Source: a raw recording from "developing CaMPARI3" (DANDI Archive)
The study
CaMPARI is a fluorescent calcium sensor that violet light converts permanently from green to red while calcium is high. Its fluorescence also dims reversibly on binding calcium, opposite in sign to GCaMP. CaMPARI1 and candidate variants were expressed in mice with viral vectors and compared by imaging living visual cortex.

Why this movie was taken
It is one of many recordings made to compare variants. Mouse phpV12-1 expresses variant 12 from a retro-orbitally injected PHP.N-capsid virus; depth 150 µm, excitation 950 nm. It was recorded during visual stimulation, type and timing not stored. Left: fluorescence (active neurons should darken). Right: same area, dimming below each pixel's 85th percentile, in noise units (black 1, white 11), so a calcium rise should look bright. The clip covers 0 to 59.6 s from the start of the recording, 150 frames, 0.4 s apart, each averaging 12 raw frames. It is a smoothed 172x172 px crop of a 512x512 field, enlarged 2-fold; scale not recorded. Crop and excerpt were placed using the authors' traces, so are not random. Motion and bleaching are uncorrected; noise mottle, movement, stray light or vessel shadows can also appear on the right.

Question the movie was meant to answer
Does fluorescence in this field change during the recording, where and when, and do any changes look like local calcium signals or like whole-field changes or artefacts?

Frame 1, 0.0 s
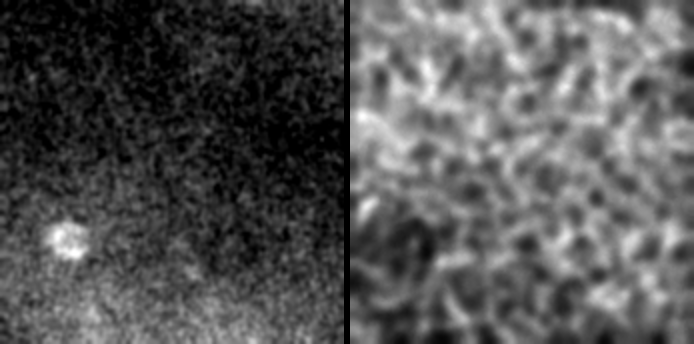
This is superficial visual cortex, probably layer 2/3 at 150 µm, where neuronal cell bodies sit in neuropil, a dense felt of dendrites and axons. The virus, carried in the blood, has delivered CaMPARI variant 12 to some of these cells. When a neuron fires, voltage-gated channels admit calcium, which binds the sensor's calmodulin domain and dims its fluorescence until pumps and exchangers clear the calcium. That reversible dimming is the readout here; permanent photoconversion would also need violet light, and none is mentioned. Visual stimulation should drive whichever neurons are tuned to it, so the test is whether single cells darken, or the neuropil or entire field does.

At the start, only one compact, roughly round cell, probably a neuronal soma, stands well above background. Faint neuropil glows on its side of the field and fades to near darkness away from it, suggesting uneven expression, or less tissue signal beneath a vessel. The dimming map is raised across the whole field, labelled or not, so everything begins below the level it holds for most of the clip; shared light or the optics must be involved, because unlabelled tissue cannot dim through calcium. The map is lower over the soma partly because bright pixels are noisier, so the cell's brightness above nearby neuropil is the safer guide, and that is high. This fits low calcium, though one frame cannot prove it. No cell-shaped patch marks a local calcium signal.

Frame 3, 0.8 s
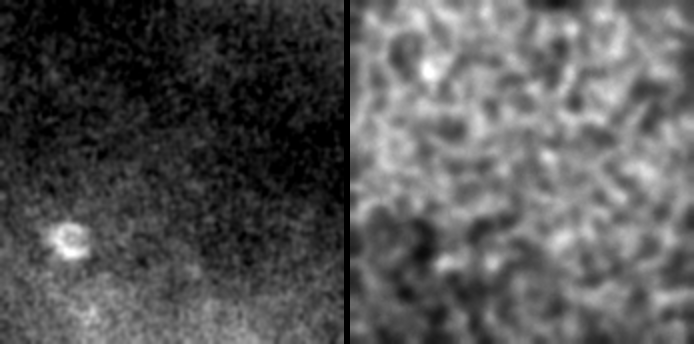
The labelled neuron stays at rest over this interval: its soma keeps its brightness above the neighbouring neuropil, so it shows no sign of the calcium rise that spiking would cause. Its fluorescence now reads more clearly as a ring around a dimmer centre. That fits a sensor held in the cytoplasm and largely kept out of the nucleus, as the nuclear export signal does in published CaMPARI versions, and supports calling this a neuronal soma. Because the centre was already slightly dim at the start, the clearer ring is probably reduced noise or a slight focus shift rather than calcium.

The neuropil beside and below the soma is also steady, but not at its brightest: the map remains raised over it, as over the nearly unlabelled tissue. A shared low level that includes tissue with almost no sensor points to background light rather than calcium. A small bright map spot in the nearly unlabelled tissue has no matching cell and is probably noise carried between smoothed frames.

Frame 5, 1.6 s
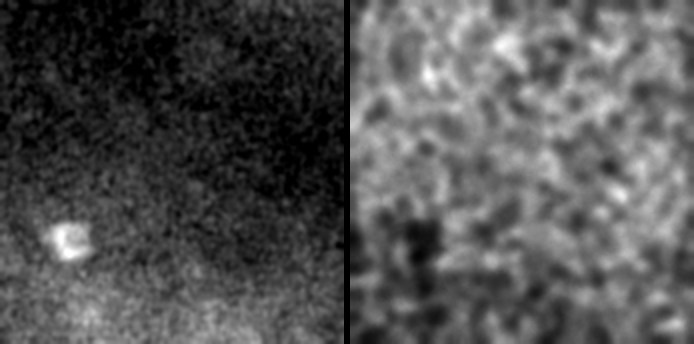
The labelled neuron remains at its calcium baseline. Its soma stays as bright relative to the neuropil as at the start, so the cytoplasmic sensor is still mostly in its bright, calcium-poor state. The ring now looks more like a C, thinner on one side. A spike-driven calcium rise is an unlikely cause: calcium entering a soma spreads through it well within a second, so the whole ring should dim together, and it does not. Noise or a slight focus shift through the rim and nucleus is more likely.

The neuropil below the soma shows only patchy flicker and no net change, so there is no sign of shared input activity. It still lies below its usual level for the clip, as does the nearly unlabelled tissue, so the shared dim background persists unchanged. The small map spots that last across these frames lie in nearly unlabelled tissue with no visible cell, and the temporal smoothing could keep noise there that long. If a stimulus was on, it drove no detectable response here.

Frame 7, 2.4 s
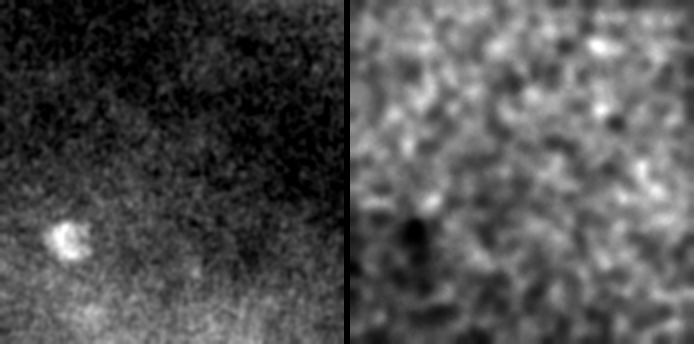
The labelled neuron is still at rest, with no sign of a spike-driven calcium load. Its soma stays bright, and if anything gains slightly over the neuropil, so most of its CaMPARI is still in the bright, calcium-poor state. Its low patch on the dimming map has narrowed, lifting slightly on the side where the rim already looked thin, while the opposite side of the cell stays full and bright. A slight shift in the plane through the cytoplasm and off-centre nucleus, or noise, explains this one-sided change better than calcium, which should dim the whole ring.

A small map spot builds up just beyond the soma's edge, away from the brighter neuropil. A dendrite could lie there, but no labelled process is visible and neighbouring tissue flickers about as strongly, so noise is more likely. The neuropil below stays steady at the same low shared level as the nearly unlabelled tissue, giving no evidence of shared synaptic drive.

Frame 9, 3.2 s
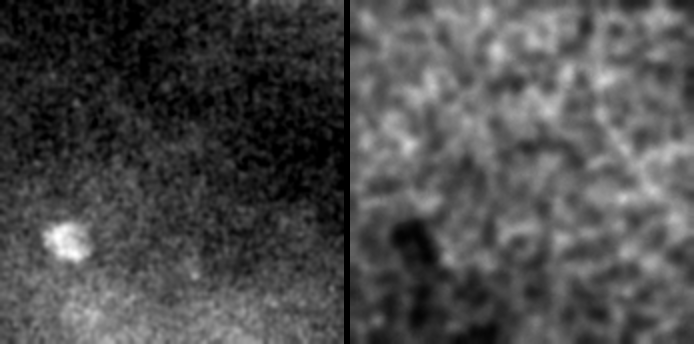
The labelled neuron stays at rest, and its thinned side has recovered. The soma looks fuller, with the gap in its ring mostly closed, and its low patch on the dimming map widens again into a cell-sized oval. A quick refilling on one side of the cell fits a small focus shift or noise, and no calcium rise came before it. The neuropil beneath the soma also sits slightly nearer its brightest level, opposite to what shared synaptic activity would cause.

In the nearly unlabelled tissue, some of the separate map spots merge into a thin, faint slanting line. My earlier reading of them all as noise is therefore less certain, because a dendrite or axon could produce such a line. No matching process shows in the fluorescence, however, and the line is no stronger than the surrounding mottle. A calcium signal in a fine process, a process drifting out of focus, and chance alignment of noise all remain possible.

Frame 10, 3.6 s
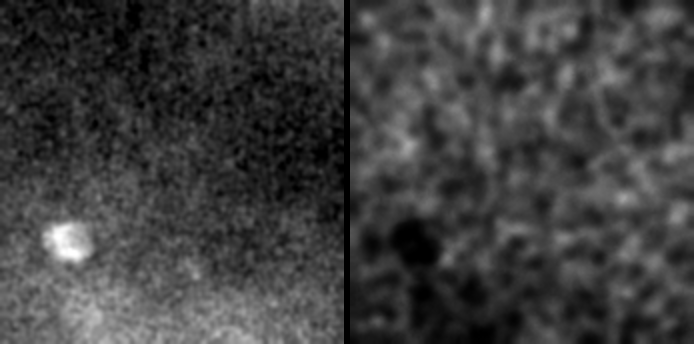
The whole field brightens together over this interval, the first shared change in the clip, and in the direction opposite to a calcium rise. The dimming map darkens over the soma, the neuropil and even the nearly unlabelled tissue. A simultaneous fall in calcium is an unlikely cause, because tissue with little sensor has little calcium-dependent fluorescence to regain. Extra light reaching the detector, perhaps from the visual stimulus screen, fits better; a change in laser power or focus is also possible. Without stimulus timing, this cannot be taken as a stimulus onset.

The labelled neuron shows no calcium rise of its own: its soma stays bright, and its low map patch becomes rounder and darker. A small calcium-driven dimming could, however, be hidden under the added light.

The faint slanting line weakens and breaks up along with its surroundings, so its fading cannot be read as calcium clearing from a process. Traces of it remain, which smoothing between frames could explain.

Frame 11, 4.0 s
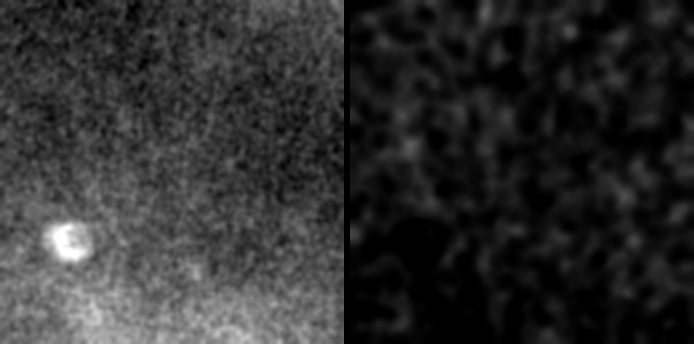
The shared brightening strengthens and now dominates the field, with no sign of calcium entering any cell. The nearly unlabelled tissue lightens clearly along with the neuropil, and the dimming map falls close to black almost everywhere. Soma, neuropil and nearly unlabelled tissue have all gained about the same absolute amount of light since 3.2 s. Tissue with so little sensor could hardly gain this much by releasing calcium, and a laser power change should add most where the sensor is brightest, so neither fits. An even lift points to light added from outside, perhaps the stimulus screen. If it is the screen, this marks a stimulus but not a neuronal response.

The labelled neuron's soma stays bright, its ring again clear around a dimmer centre, and it keeps its lead over the neuropil, so no large calcium rise is evident. Its map patch blends into the surroundings because these have darkened to meet it. The slanting line has dissolved into weak spots, leaving no support for an active process.

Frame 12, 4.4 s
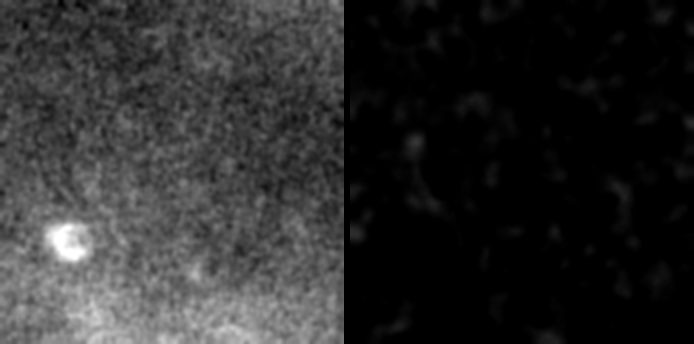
The shared brightening continues and deepens, still with no sign of calcium entering a cell. Nearly all the tissue, labelled or not, has now left the dimming map, while the fluorescence lightens only modestly. The lift has built over several frames, so it looks more like a sustained change in light than a single brief flash, although smoothing could stretch a shorter one. Light from the stimulus screen remains the likeliest source.

The labelled neuron's soma stays bright, with its ring open on the side that thinned before, so the focus or noise explanation still holds. The black map cannot prove it silent, because added light could cancel a small calcium-driven dimming.

One weak map spot outlasts its surroundings, with a faint curved tail running toward the soma. A dendrite could take that path, but no labelled process is visible there and the spot itself is fading, so leftover noise is more likely than local calcium entry.

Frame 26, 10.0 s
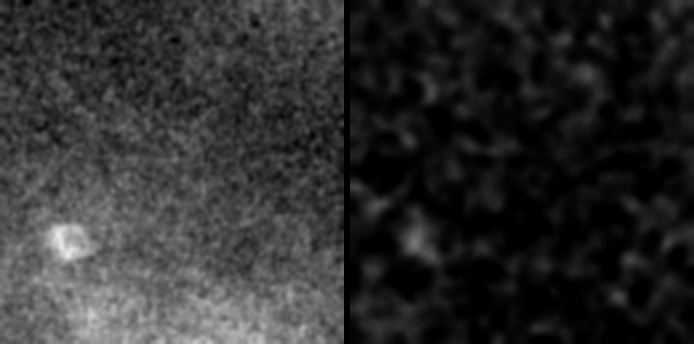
The labelled neuron now gives the clip's first candidate calcium rise. Its whole soma dims, with the ring still in place but clearly fainter, and the dimming map shows a cell-sized patch over it, the strongest in the field. The soma's brightness above the neuropil has sagged slowly since about 4 s, losing about a fifth by 9.2 s, and then falls faster to 10.0 s.

The shared lift is mainly an abrupt step near 4 s. It holds until about 8 s, then fades only partly: mottle returns across labelled and unlabelled tissue alike, but roughly two thirds of the added light remains. Light from a display that came on near 4 s and became dimmer near 8 s could do this. Losing part of that light cannot explain the soma, which falls much further than its surroundings, while the neuropil just below changes only with the field.

Spiking that loads the cytoplasm with calcium is therefore likely, though a focus shift could also dim one cell. The steep fall follows the end of the lift by about a second. The slow sag before it could be a weaker, earlier response during the lift, or slow focus drift.

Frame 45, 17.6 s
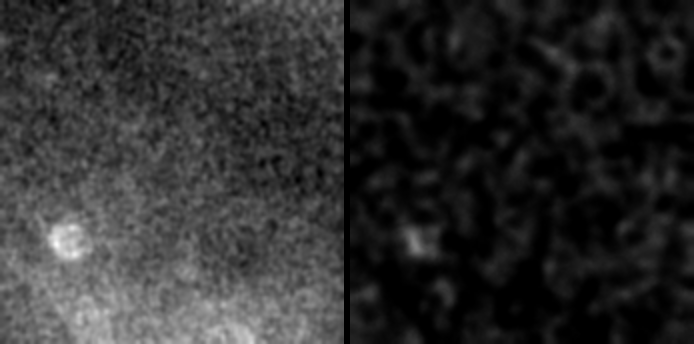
The labelled neuron now shows a convincing calcium transient. By 11.2 to 11.6 s its soma has dimmed until the ring almost merges with the neuropil, losing more than half of its initial brightness above it, and the dimming map is saturated over part of this one cell. Recovery is slower: the patch weakens through 12.4 and 13.6 s, and the ring is only partly restored by 15.2 s, in the same place. This fast fall and slow return fits a spike burst loading the cytoplasm, then pumps clearing calcium and the sensor releasing it. In other work CaMPARI1 is known for slow calcium unbinding (PMC6202339), so the sensor may set part of this pace. Neighbouring neuropil does not dim, and a focus shift would be less likely to give this time course.

A second, weaker shared lift spans about 12 to 16 s, probably added light again. The soma recovers relative to the neuropil too, so that light does not explain the recovery. As the lift ends, the soma dips slightly again at 16.4 to 17.2 s, by about a tenth, which could be a few more spikes or small movement. The main response falls between the two lifts, so it was not simply uncovered when the first ended; its link to the stimulus is unknown. The soma is still dimmer than before the steep fall at 17.6 s, consistent with residual calcium.

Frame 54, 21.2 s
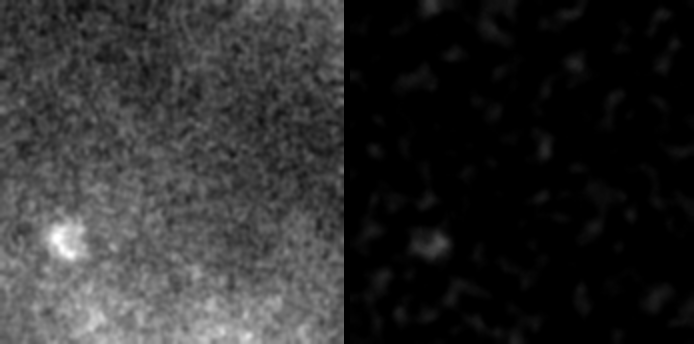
The labelled neuron finishes recovering from its transient, and the field enters a third shared lift. By 20.0 s the soma's brightness above the neuropil is back to its level just before the steep fall, though about a fifth below that of the first seconds. The dimming map empties across labelled and nearly unlabelled tissue alike, and by 20.8 s it is almost black. The three lifts begin 8 s apart, which strengthens the case for light from a repeating stimulus and weakens slow drift. Published CaMPARI recordings in visual cortex showed gratings for 4 s followed by 4 or 8 s of gray (PMC9871923); a 4 s on, 4 s off cycle would give this rhythm. No large cell-wide dimming appears in the gap before this lift. The earlier transient was therefore not a fixed response to every cycle; it may reflect tuning to one stimulus, or spontaneous firing.

The soma's weak map patch fades as the cell brightens through 20 s, so most of the 17.6 s remnant was probably calcium still being cleared. By 21.2 s a faint patch lies only at the side where the ring opens into a C, while most of the ring stays bright and the cell appears slightly displaced the other way. Small movement or a focus shift explains that edge better than a new calcium rise.

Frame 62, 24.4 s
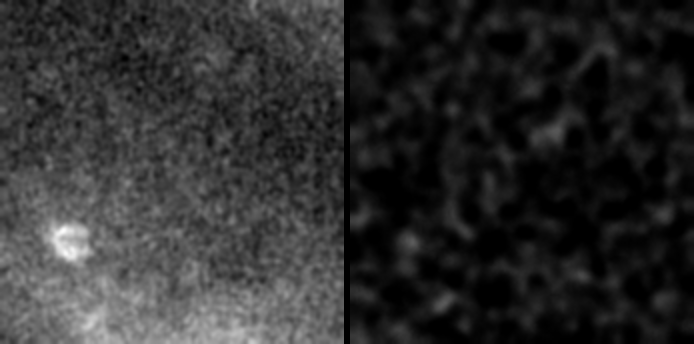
The labelled neuron stays near rest through the third shared lift, with no cell-wide dimming that would signal another spike burst. The weak map patch on its open side persists to about 22 s, drifts through the cell's middle around 23 s and lies along the opposite rim by 24.0 to 24.4 s, while the soma sits slightly toward its formerly dim side. A patch that swaps edges as the cell shifts is what small brain movement would produce. This weakens a new calcium rise as the explanation, since calcium should dim the cytoplasm throughout the soma, and the soma's brightness above the neuropil barely changes.

Mottle returns across labelled and nearly unlabelled tissue by 24.0 to 24.4 s as the added light fades. This lift lasted about 4 s, much like the earlier ones, which again fits a repeating stimulus light rather than shared neuronal activity. A small spot in the neuropil below the soma persists, but it is only as strong as the returning mottle and could be movement too.

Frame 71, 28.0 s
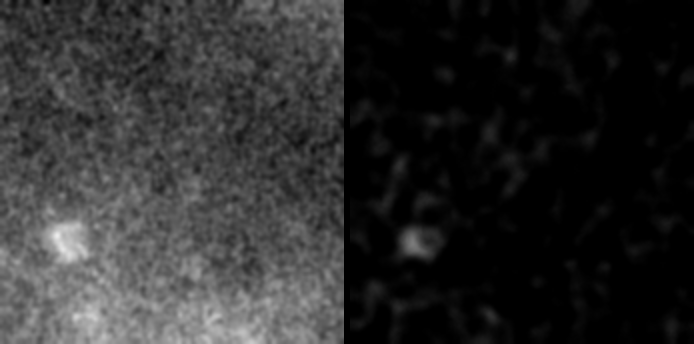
The labelled neuron fires a second convincing calcium transient. Its dimming starts along one rim at 24.8 s, fills most of the soma by 25.6 s and peaks around 26.4 to 26.8 s, when the soma has lost about a third of its brightness above the neuropil. The map patch then weakens to a faint ring around a dark centre by 28.0 s, placing the remaining dimming in the cytoplasm, where the sensor sits. As the soma brightens again in the same place, reversible calcium binding explains this better than bleaching or lasting drift. Nearby neuropil shows no matching dimming, so spiking in this cell is the likely source.

A fourth shared lift builds from about 27.2 s, keeping the 8 s rhythm, but the soma also recovers relative to the neuropil, so the recovery is not only added light. The steep fall of each transient began within a second or two of a lift ending, whereas only a slight dip followed the second lift. That could reflect a response to the stimulus, tuned or unreliable, though two events cannot rule out spontaneous firing. The rim patch I assigned to movement at 24.4 s may partly have been this rise beginning.

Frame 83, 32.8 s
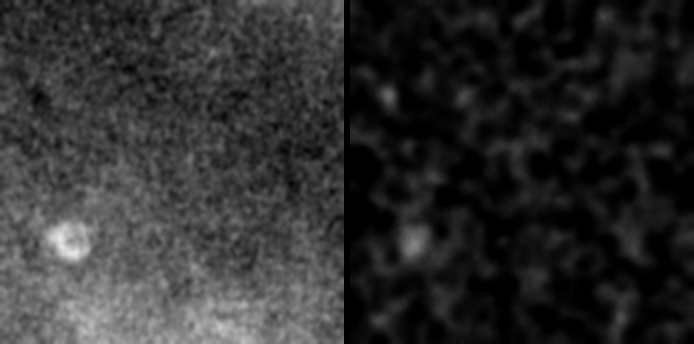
The labelled neuron does not simply finish recovering. Its dimming rebounds along one side of the soma at 28.8 to 29.6 s, broadens to nearly cell size at 30.4 s, then mostly clears by 32.0 s as the ring brightens. More spikes adding calcium before the first load was cleared could explain this, so my 28.0 s account of a single recovery was probably too simple. The rebound is only about a quarter as deep as the transient before it, close to what noise or small movement can produce, so it is tentative. The lopsided patch could reflect thicker cytoplasm beside an off-centre nucleus.

The fourth lift fades by 32.8 s, with mottle returning across labelled and nearly unlabelled tissue alike. The soma now dims more than its surroundings, and a compact patch over it again exceeds most of that mottle. Another calcium rise is probably beginning at this lift's end; the still-clear ring argues against a large transient yet.

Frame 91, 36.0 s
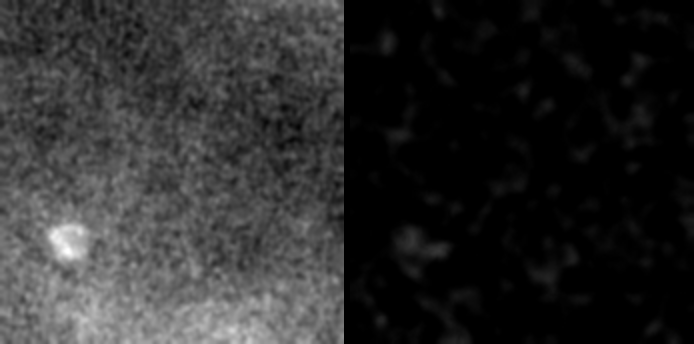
The labelled neuron takes up calcium again, but less than in its two main transients. The dimming patch over its soma strengthens by 33.2 s while the surrounding mottle barely changes, and by 33.6 s the soma has lost about a sixth of its brightness above the neuropil. It recovers partly by 34.4 s, then dips slightly once more at 35.2 s. A smaller spike burst, perhaps with a few later spikes, and slow calcium clearance and release from the sensor would fit. The ring stays visible and the patch is lopsided, bending around a dark notch. Cytoplasm around an off-centre nucleus could give that shape, but the ring also changes outline, so movement may contribute.

Nearby neuropil shows no comparable sustained dimming. The fifth shared lift is building by 35.6 s, keeping the 8 s rhythm. By 36.0 s the soma is also back to its earlier brightness relative to the neuropil, so the patch's near disappearance is mostly real recovery. Dimming has now begun near the end of three of four lifts, which makes a stimulus-linked but variable response more plausible, though still unproven without stimulus timing.

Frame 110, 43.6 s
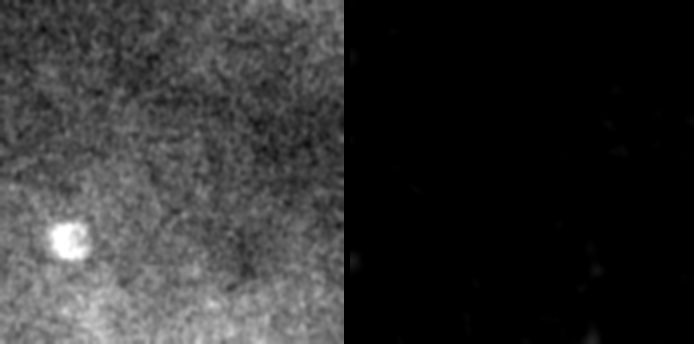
The labelled neuron comes out of its last calcium rise and shows no new one. From 38.4 to 40.0 s its soma brightens markedly, then stays bright and looks fullest at 43.6 s, while the nearby neuropil changes much less. Its brightness above the neuropil has returned to the level of the first seconds, before any transient. Clearance of leftover calcium, returning the sensor to its bright state, probably explains much of this. Shared light alone should not favour one cell so strongly. The ring looks filled at display white, but its centre is still dimmer than the rim, much as at the start. A small bright point in the neuropil sharpens briefly near 42 s and then fades, so a focus shift bringing more cytoplasm into the plane could still contribute.

No dimming follows the fifth lift, so clear responses near lift ends now number three of five, keeping any stimulus link variable. The shared rhythm is also less clear: mottle returns only weakly at 38.4 and 41.2 s before the map empties again. A higher underlying light level or slow focus drift may now add to the repeating light.

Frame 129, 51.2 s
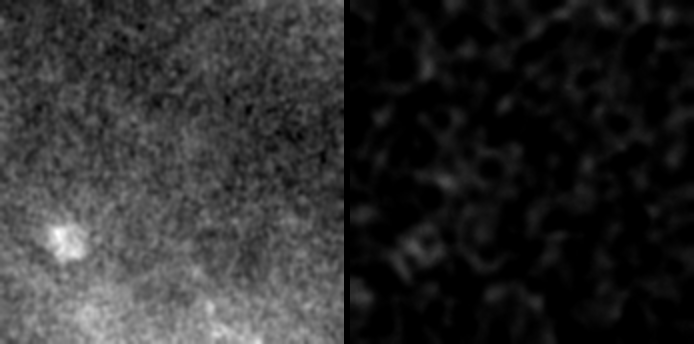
The labelled neuron begins dimming again, in small steps. Its soma stays bright to about 47 s, then loses about a sixth of its brightness above the neuropil by 49.2 s while the ring reopens to a C. It recovers slightly near 50 s and falls again by 51.2 s, when a faint ring-shaped patch, where cytoplasmic sensor would dim, lies over it on the map, barely above the surrounding mottle. The first step is about as deep as the smaller event at 33 s, so a small calcium rise could cause it, but so could the cell leaving a favourable focus. The dimming is slower and weaker than in the two main transients.

Mottle returns across labelled and nearly unlabelled tissue between 47.2 and 48.8 s, about when the 8 s rhythm predicts a sixth lift to end. This restores some support for repeating stimulus light, and shows that the higher underlying level seen around 40 to 44 s was temporary. The first dimming step coincides with that lift's end, so it may be another weak response of the same kind. The nearby neuropil gives no distinct signal of its own.

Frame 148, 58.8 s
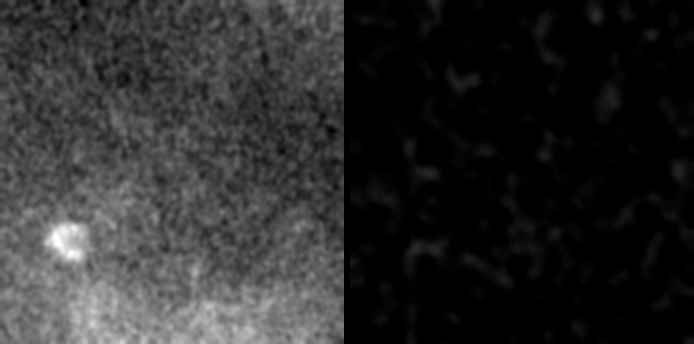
The labelled neuron takes up calcium again, a moderate transient that supports the weak rise I left open at 51.2 s. Its faint ring-shaped patch becomes a filled, cell-sized one by 52.4 s, when the soma has lost about a fifth of its brightness above the neuropil, while the rest of the map darkens. Shared light should hide dimming, so the loss belongs to this cell, probably from a short spike burst. The patch weakens by 53.6 s, shrinks to one edge by 55.2 to 56.4 s and is gone by 57.6 s as the soma brightens, consistent with calcium clearance and release from the sensor. The small late remnant could be slight movement, like the rim-level flicker at 58.8 s.

This event begins about a second before a seventh lift and peaks as that lift starts, several seconds after the sixth ended. A simple response to lift ends does not fit it; spontaneous firing or a variable stimulus response both could. Mottle returns at 55.2 to 56.4 s, as the rhythm predicts for this lift's end, but fades by 57.6 s, about 3 s before another lift would be due. Nearby neuropil shows no matching transient.

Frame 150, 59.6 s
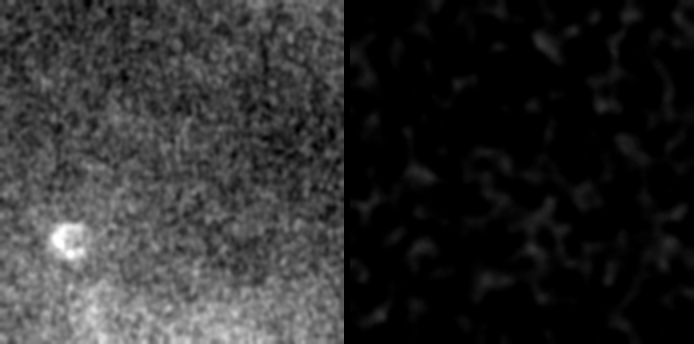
The labelled neuron ends the clip close to rest. Its soma stays bright, about four fifths of its highest level above the neuropil and similar to the gap between its two main transients, while the ring reopens into a C. The faint, curved map patch along its rim is no stronger than the mottle elsewhere, so slight movement or noise explains it better than new calcium entry.

Labelled and nearly unlabelled tissue hold the same average light level from 58 s to the end. The grainier last frame probably reflects less smoothing there, not fading light. The 8 s rhythm would next predict a lift at about 60 s, so this steady, raised level since about 57 s fits a strictly regular stimulus light less well than earlier lifts did.

Over the minute, one soma gave two strong transients, deepest near 11 and 26 s, smaller clear dimmings near 33 and 52 s, and weaker possible ones near 17, 30 and 49 s. Their confinement to this cell and their reversibility favour spike-driven calcium. The field-wide lifts look like added light, not activity. Without stimulus timing, visual drive and spontaneous firing cannot be separated, and neuropil showed no clear response.

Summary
In superficial visual cortex, spiking opens voltage-gated calcium channels. Calcium binding dims variant 12, and the sensor brightens again as calcium is cleared. Here one soma stands out. Its ring around a dimmer centre fits cytoplasmic sensor kept out of the nucleus.

The neuron was brightest relative to its neuropil in the first 4 s, then sagged by about a fifth before a steep fall at about 9 s. It gave two strong transients, deepest near 11.5 s and 26.5 s, each falling steeply over about 2 s and recovering more slowly. At its deepest the first had removed over half of the soma's starting brightness above the neuropil; the second removed about a third. Smaller dimmings followed near 33.5 and 52 s, about a sixth and a fifth, with weaker ones near 17, 30 and 49 s. Spike bursts are the likely source, though spikes were not recorded. It ended close to rest.

Labelled and nearly unlabelled tissue also brightened together. An abrupt step near 4 s added about the same amount of light everywhere, and about two thirds or more of it remained for the rest of the clip. Smaller lifts of about 4 s began near 12, 20, 28, 36 and 52 s, an 8 s rhythm that was blurred around 38 to 47 s and after 57 s. Light from a stimulus screen is the likeliest source: published CaMPARI recordings used 4 s gratings followed by 4 or 8 s of gray (PMC9871923). Bleaching cannot be judged from the raw level, because of that step. No permanent photoconversion can be judged here.

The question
Partly answered. Fluorescence does change, in two ways. Local signals are confined to one soma: the cell-wide, reversible dimmings at about 9–16 s and 24.8–28 s are convincing, those at 32.8–36 and 51–54 s are smaller but clear, and those near 17, 30 and 49 s are tentative because noise, movement and focus could produce them. Neighbouring neuropil shows no matching dimming. Whole-field lifts, largest at 4 s, add similar light to soma, neuropil and nearly unlabelled tissue, so they look like stray light rather than activity. One-sided rim flicker, as at 21.2 and 59.6 s, is probably movement or noise. The movie cannot show whether visual input drove the neuron, because stimulus timing is missing.

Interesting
1. Steep dimming began near the end of the first, third and fourth lifts, with smaller dips at the end of the second and sixth and none after the fifth; the 52 s event instead began about a second before a lift. If the lifts mark grating periods, this neuron may respond mainly to stimulus offset or the gray screen, with variable strength; spontaneous firing could also explain it. Low confidence. Test by aligning many repeats to logged stimuli while tracking running and pupil size.

2. The second strong transient rebounded slightly near 29–30 s before it had fully cleared. More spikes may have added calcium to the remaining load. Low confidence, because the rebound was shallow and lopsided. Test with simultaneous cell-attached recording and faster, motion-corrected imaging.

3. From 38 to 44 s the soma regained the brightness above neuropil that it had in the first seconds, having stayed lower in between. Calcium or slow sensor unbinding may have kept it partly dim through the run of transients, or slow focus drift may have done so. Neither can be excluded. Test with volumetric imaging and a calcium-insensitive red marker expressed in the same cell.

